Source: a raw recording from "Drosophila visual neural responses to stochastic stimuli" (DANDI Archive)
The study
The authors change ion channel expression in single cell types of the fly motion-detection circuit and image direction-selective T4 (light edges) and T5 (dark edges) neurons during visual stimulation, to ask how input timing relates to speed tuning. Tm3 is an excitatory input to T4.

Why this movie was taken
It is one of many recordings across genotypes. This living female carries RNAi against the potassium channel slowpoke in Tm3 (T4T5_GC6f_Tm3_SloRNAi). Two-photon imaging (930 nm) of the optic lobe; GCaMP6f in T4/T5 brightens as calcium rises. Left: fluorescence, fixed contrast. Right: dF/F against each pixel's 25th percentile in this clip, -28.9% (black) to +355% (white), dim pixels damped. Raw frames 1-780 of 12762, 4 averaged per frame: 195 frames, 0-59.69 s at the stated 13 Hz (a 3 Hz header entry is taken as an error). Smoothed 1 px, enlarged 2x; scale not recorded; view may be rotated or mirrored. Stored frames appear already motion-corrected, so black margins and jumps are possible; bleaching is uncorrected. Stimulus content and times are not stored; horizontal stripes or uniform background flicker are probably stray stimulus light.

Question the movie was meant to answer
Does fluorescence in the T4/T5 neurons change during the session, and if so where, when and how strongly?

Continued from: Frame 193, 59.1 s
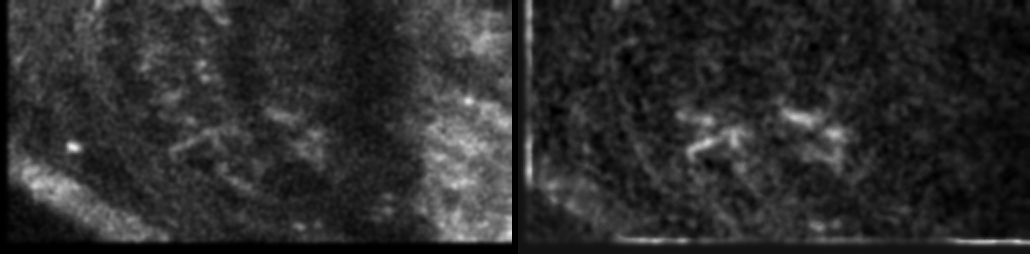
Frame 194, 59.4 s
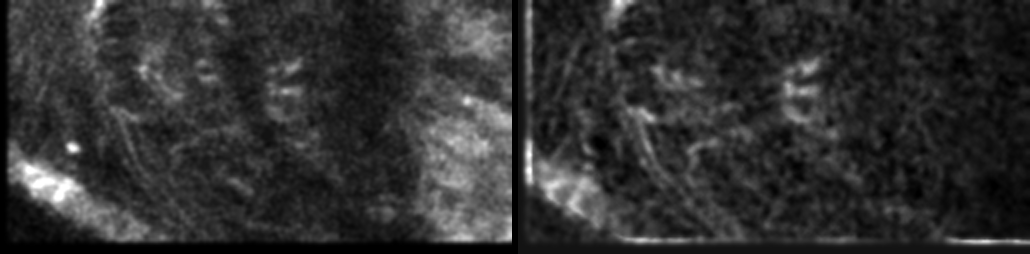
The T4/T5 response moves another step along both bands, while T4 dendrites and neurites probably respond more strongly beside them. In the band nearer the dense mass, the patches of 59.1 s fade and a comb-like group of short processes lights up just beyond them, probably neighbouring boutons or fine branches. In the second band, the branching process fades to a trace in place and a patch farther along rises. This continued order, opposite to the third and fourth bouts, supports a stimulus sweeping back across the receptive fields.

The curved band brightens into a coarse mesh, well over twice its resting level, and long paired strands sharpen between it and the dim tissue. They appear in the same place and the same way as in the first and third bouts, when stray light was also rising. The mesh could be overlapping T4 dendrites in the medulla and the strands their neurites, driven by a light edge. Neither brightened in the second and fourth bouts, when stray light fell. The punctum between band and strands keeps its place and brightness, so a change in depth is an unlikely cause, although it cannot be excluded.

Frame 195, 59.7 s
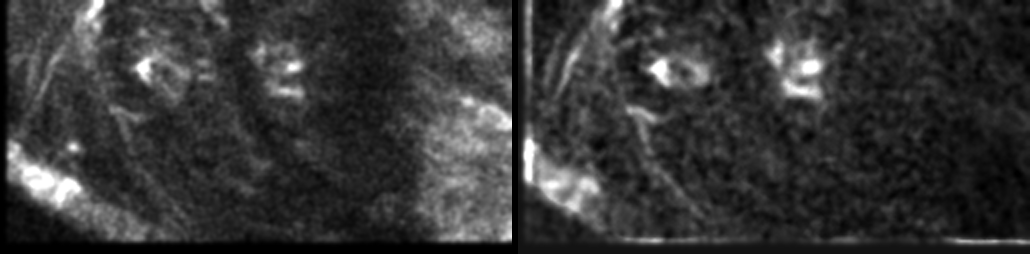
The T4/T5 response is still strong and advancing when the clip ends. In the band nearer the dense mass, the comb's deepest arc falls by more than half while its next two processes brighten nearly in place, one to the top of the dF/F scale, and a new site lights up beyond them. In the second band, the patch of 59.4 s strengthens into a ring with one intense end, close to where a ring appeared in the first bout. Neighbouring cells are probably still being recruited in turn as an edge crosses their receptive fields.

The far end of the curved band reaches almost three times its resting brightness while its nearer part stops rising, one of the paired strands fades and others sharpen above the band. Activity therefore seems to pass along the T4 dendritic layer away from the dim tissue, opposite to the third bout. The punctum beside the band stays within its usual brightness, so calcium is a better explanation than focus.

Over the minute, fluorescence does change: five brief, local bouts, 10-14 s apart, each of the first four returning to rest in the processes. They match the rise and fall of stray light, which points to visual drive by light and dark edges in turn. That pattern alone cannot reveal slowpoke's effect in Tm3.

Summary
T4 and T5 neurons compare inputs arriving from neighbouring points in visual space and depolarize when light or dark edges move in their preferred direction. Calcium then enters and GCaMP6f brightens. Tm3, in which slowpoke is knocked down here, excites T4 but is not imaged.

The cells rested until about 8.6 s, then responded in five short bouts: about 8.6-12.5 s, 21-25 s, 32.3-37 s, 46-48 s, and from 56.6 s to the clip's end. In each, activity swept along two bands of dim tissue, probably T4/T5 terminals in lobula plate layers, with neighbouring sites lighting up and fading in turn over tenths of a second. Signal outside the tissue, probably stray stimulus light, rose during the first, third and fifth bouts and fell during the second and fourth, so light and dark edges probably alternated. The curved band and its strands brightened only in the three light bouts, as expected of T4 dendrites and neurites. Cell bodies in the dense mass responded weakly and slowly.

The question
Fluorescence clearly changes. Brief, local rises recur about every 12 s (10-14 s between onsets), in two bands, with the curved band joining in alternate bouts. Several sites approach or exceed the dF/F ceiling of +355% (22.5, 33.8, 35.4 and 59.7 s), against uniform low speckle at 43.1 s. The curved band reaches nearly three times its resting brightness at 33.2 and 59.7 s. A soma-like profile above the mass rises by about a third to a half after the first and third bouts and takes seconds to decline. Processes return to rest within about 1-2 s of the end of each of the first four bouts.

Strength is less certain, because dim resting fluorescence, stray light and scale saturation affect it. Tissue slips are small, and a resting punctum keeps its brightness after the first 5 s, so displacement is unlikely to explain the large signals. Exact stimulus content, the identity of each band and any slowpoke effect remain unresolved. An unmanipulated control fly shows bouts within a few seconds of the same times, so the pattern itself is not due to the knockdown.

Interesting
1. Opposite sweeps. The first, second and fifth bouts ran away from the dense mass; the third and fourth ran toward it. A light edge and then a dark edge may move one way, followed by the same pair the other way. Both bands respond in both directions, which could mean mixed layers or weaker non-preferred responses. Sure of the directions, unsure of the cause. Test: align site-by-site onset times with recorded edge direction, labelling the layers.

2. Light and dark bouts differ. The curved band and strands respond when stray light rises and stay flat when it falls, so T4 may dominate alternate bouts and T5 the others. Moderately sure, as the control fly's curved band also brightens in light bouts. Test: express GCaMP6f in T4 or T5 alone, with a calcium-insensitive red marker to exclude focus change.

3. Processes return to rest quickly. Any prolonged Tm3 drive may be brief or filtered downstream, but this is weak evidence. If T4 drives the light bouts, those are where slowpoke loss in Tm3 should show. Test: compare decay and speed tuning of light and dark bouts with matched controls, and image Tm3 directly.

